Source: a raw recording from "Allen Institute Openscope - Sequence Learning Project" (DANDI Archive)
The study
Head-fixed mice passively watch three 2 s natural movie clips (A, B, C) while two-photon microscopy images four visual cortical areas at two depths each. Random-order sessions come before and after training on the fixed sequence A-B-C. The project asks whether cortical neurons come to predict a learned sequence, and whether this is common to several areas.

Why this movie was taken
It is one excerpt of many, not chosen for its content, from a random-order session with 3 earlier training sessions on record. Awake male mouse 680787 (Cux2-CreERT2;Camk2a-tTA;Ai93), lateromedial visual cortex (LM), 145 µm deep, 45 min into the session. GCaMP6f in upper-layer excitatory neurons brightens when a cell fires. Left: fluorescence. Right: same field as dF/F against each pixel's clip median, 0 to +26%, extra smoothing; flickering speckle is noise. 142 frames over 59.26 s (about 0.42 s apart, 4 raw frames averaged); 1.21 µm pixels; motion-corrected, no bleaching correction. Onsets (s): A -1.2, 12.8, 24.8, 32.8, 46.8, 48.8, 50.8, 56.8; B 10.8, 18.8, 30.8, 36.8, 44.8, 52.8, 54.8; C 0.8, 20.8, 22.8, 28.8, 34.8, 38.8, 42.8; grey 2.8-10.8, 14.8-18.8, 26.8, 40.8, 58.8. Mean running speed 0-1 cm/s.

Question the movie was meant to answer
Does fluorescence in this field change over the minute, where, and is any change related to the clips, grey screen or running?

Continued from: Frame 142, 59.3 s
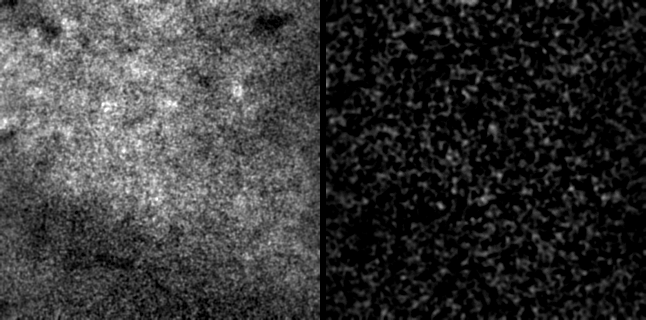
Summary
In LM's upper layers, excitatory neurons fire sparsely. Spikes admit calcium, GCaMP6f brightens, and clearance dims it, typically to about a third of its peak within one 0.42 s frame. Small groups took turns through the minute, and many of the same cells returned at the same moment of a clip. A neuron in the dimmer tissue fired 1.5-1.7 s into all eight A clips (0.4 to 58.4 s). An edge neuron or dendrite fired early in six of seven C clips, missing only the one at 20.8 s. One late-B cell fired in six of seven B clips (weakly at 12.2 s, then 32.4, 38.2, 46.2, 54.2 and 56.3 s), missing the one at 18.8 s. An early-A group lit at 13.4, 25.6, 33.6, 47.5 and 49.6 s with changing membership. Long grey was mostly quiet, with occasional spontaneous bursts (6.7, 15.1 and 18.5 s). Diffuse glow rose and fell by roughly a tenth during clips and grey alike, while fine tissue structure stayed in place.

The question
Yes: fluorescence changes, as brief bursts at scattered, roughly soma-sized sites, and many bursts follow the clips. Activity maps from the same phase of the same clip resemble each other more than in any of 500 shuffles of the clip order. Bright sources were detected about ten times less often in grey than in clips once the first 0.7 s after a clip is set aside. The field-wide glow has at most a weak link to clip phase. It was slightly higher in the three 3 s periods with 1 cm/s of running and peaked in the first (19.8 s), but so little movement cannot settle the matter. There is no lasting change over the minute. No field-wide response marks broken sequences, and learned prediction cannot be judged from so few transitions.

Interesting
First, timing is reliable but strength is not. The late-A cell grew stronger in the last four A clips, while two early-A cells strong at 13.4 and 25.6 s faded. The spot beside the 25.6 s leader kept firing at 33.6 s without it, so it is probably a separate neuron. In mouse V1, movie responses are also precise in time but vary in gain across weeks (PMC8397750). I am confident of the matches, not of the cause. Many repeats would separate adaptation from drift in state.

Second, the clips at 18.8 and 20.8 s were the least typical: usual late-B and early-C cells were silent, others fired, the glow peaked and the mouse moved slightly. A change in arousal or gaze could do this; confidence is low to moderate. Pupil and eye tracking would test it.

Third, three A clips in a row silenced the early-A group by the third pass but spared the late-A cell. Adaptation could differ between cells, or the broad dip in fluorescence then could have contributed. Repeating each clip many times would tell.

